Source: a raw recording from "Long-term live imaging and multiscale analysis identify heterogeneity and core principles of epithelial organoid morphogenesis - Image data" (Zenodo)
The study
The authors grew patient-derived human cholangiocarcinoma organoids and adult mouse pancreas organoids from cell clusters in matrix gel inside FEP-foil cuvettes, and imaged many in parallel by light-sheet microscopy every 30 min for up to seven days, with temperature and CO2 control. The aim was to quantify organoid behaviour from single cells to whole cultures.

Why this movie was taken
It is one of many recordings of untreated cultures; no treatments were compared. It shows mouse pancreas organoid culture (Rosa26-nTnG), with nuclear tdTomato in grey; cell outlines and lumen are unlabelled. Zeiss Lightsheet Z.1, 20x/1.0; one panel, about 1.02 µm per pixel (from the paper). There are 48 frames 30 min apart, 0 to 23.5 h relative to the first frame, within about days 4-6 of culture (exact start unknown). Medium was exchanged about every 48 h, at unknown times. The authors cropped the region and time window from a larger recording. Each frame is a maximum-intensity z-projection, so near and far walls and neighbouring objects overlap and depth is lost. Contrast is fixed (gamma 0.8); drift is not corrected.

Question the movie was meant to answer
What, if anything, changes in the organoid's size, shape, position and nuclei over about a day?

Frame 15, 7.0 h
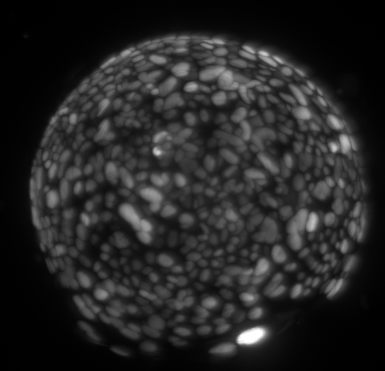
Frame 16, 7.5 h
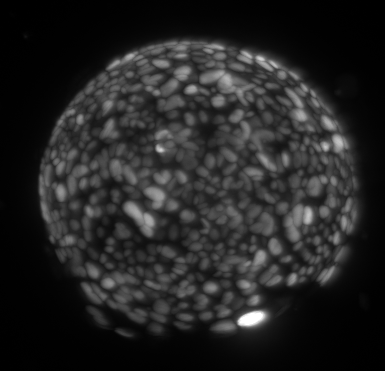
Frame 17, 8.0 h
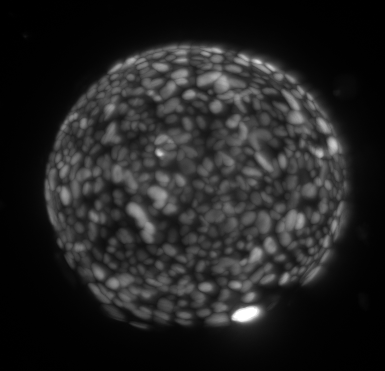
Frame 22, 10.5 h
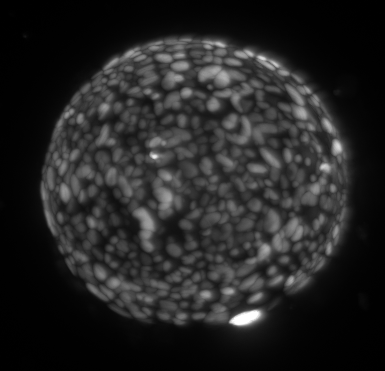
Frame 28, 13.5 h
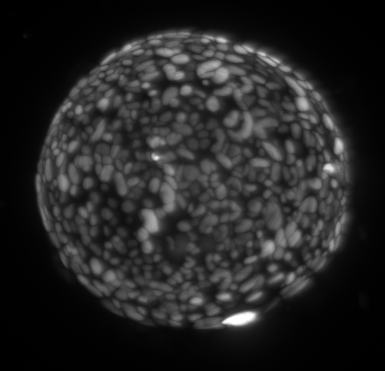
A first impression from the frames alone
Refilling is one-sided: the lower and right margins stay near their collapsed positions while the top and left pass their pre-collapse limits. Seen: the collapse draws all sides in, the lower side most. Over the next 15.5 h the upper and left margins advance and end beyond their 7.0 h positions. The lower margin, with the very bright nucleus, hardly moves back and the right margin recovers only a little. Debris stays still, so this is not stage drift. Inference: one leak-and-refill cycle can displace a cyst without crawling, as a ratchet. It is odd that the cyst does not simply reoccupy the space it vacated below. The gel may have relaxed into it, the lower wall may be tethered or less extensible, or the upper gel may be softer.

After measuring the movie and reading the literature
One collapsed organoid refills off-centre and ends shifted
In one hollow mouse pancreas organoid that suddenly shrank, the outline regained about 97% of its area over 15.5 hours but ended roughly 18 micrometres off its old position, because the shrinking pulled in one side most and the regrowth favoured the other; the cause is unknown.

What could not be tested comes first: there is no marker of rupture or fluid, no 3D outline and no beads, so the cause is open. The main test I could run on my own preferred cause came out only partly in its favour.

Seen, in one organoid and one collapse: a hollow ball of cells about 330 um across lost 18% of its projected area between 7.0 and 8.0 h, then regained it to 97%. The top ended about 15 px and the left 7 px beyond their old limits. The bottom regained only 4 of 25 px and the right edge 9 of 18. Nine circle fits, including ones that ignore the lower side, give a net shift of 16-19 px up and 5-8 px left. Specks in the gel moved only 1-2 px, so the stage did not drift. The first reader's observation is therefore confirmed, with one change: about half of the upward shift happened during the collapse, because the bottom recoiled most, not during refilling.

Over the whole refill the outline resembles a balloon growing away from a still patch at the lower right (R2 0.90), where a notch and a very bright cell lie. But a truly fixed patch predicts that the centre moves as fast as the radius grows. The ratio was 0.4-0.7 overall and unstable between halves, and the fixed point of the tracked nuclei was inside the rim and wandered. The region was at most partly held.

Displacement 'without crawling' is not shown. Before the collapse the organoid was already moving right at about 0.9 px/h, faster than during refilling, and central nuclei moved in opposed directions as if it were rolling. The change of direction at the collapse argues against permanently softer gel above or a permanent tether below.

Projection could have hidden tilt or depth shifts, but a near-circular outline makes it unlikely to create a 16 px shift alone. Cropping does not affect positions measured against specks.

Of two other movies, mPO_11 speaks against a general rule: measured free sides regained a similar 55-70% of their loss. mPO_08 refilled unevenly in another direction, against a neighbour and without a drift check.

The nearest paper opened, PMC7903752, describes collapse and re-expansion, rotation and early migration, but not this, in the passages read. Organoid migration and rotation in Matrigel are known. Limited searches found no report of net displacement from a deflation cycle. What is left is a sound measurement of a single event.

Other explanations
1. Slow whole-organoid translation with rolling, independent of the collapse, about 35%.
For: it already moved at about 0.9 px/h before the collapse. Central nuclei move in a wide, partly opposed spread, as the near and far walls of a rolling ball would.
Against: the direction changed from right to up-left, and about 7-11 px of the upward shift comes within 1.5 h of the collapse, too fast for the earlier rate.

2. Gel asymmetry (gel fills the vacated space, or is softer above), about 18%.
For: a wall that does not return is what it predicts.
Against: a permanent soft side conflicts with the change of direction; the speck near the lower-right margin moved about 1 px or less while the wall receded, although its depth is unknown.

3. Depth or projection (tilt, or an out-of-plane pouch retracting), about 10%.
For: a separate crescent of nuclei overlaps the lower left before f17.
Against: the outline stays near-circular (eccentricity 0.30-0.40), and leaving out the lower side keeps the net shift.

4. Stage drift, threshold or brightness, below 2%: static specks, three thresholds.

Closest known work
Nearest: PMC7903752 (opened, passages). Same system, collapse and re-expansion. Left as new: the direction of recoil and refilling, and the net shift of the outline, in one organoid.
- PMC6514079 (opened, passages): about 10% of chick intestinal organoids move through Matrigel at 10-20 um/h, independent of lumen formation, and many rotate. Same: translation and rotation in gel. Differs: much faster, not linked to deflation.
- PMC7612859 (opened, passages): Matrigel is mostly linear and relaxes slowly towards zero stress, so gel rearrangement over hours is plausible; no inflation cycles in the passages read.
- PMC11925399 (abstract only): recurrent local stretching and rupture in regenerating Hydra. Differs: other organism, actin fibres focus the strain.

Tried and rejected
- Stage drift: rejected.
- Threshold or lower-side segmentation effect: rejected by nine fits.
- Repeated or spliced frames: none.
- Fully pinned patch: tested, not supported; narrowed to partial holding.
- Sparser bottom wall before collapse: not shown.
- Expelled debris below the organoid: faint spots after f19 could not be tracked (correlations 0.5-0.7); not used.
- Top-right ghost object: tracking unreliable; not used.
- First edge measure in the other movies jumped between nuclei and neighbours; replaced.
- Nuclear affine fits mix near and far walls (median residual 5-7 px); approximate only.

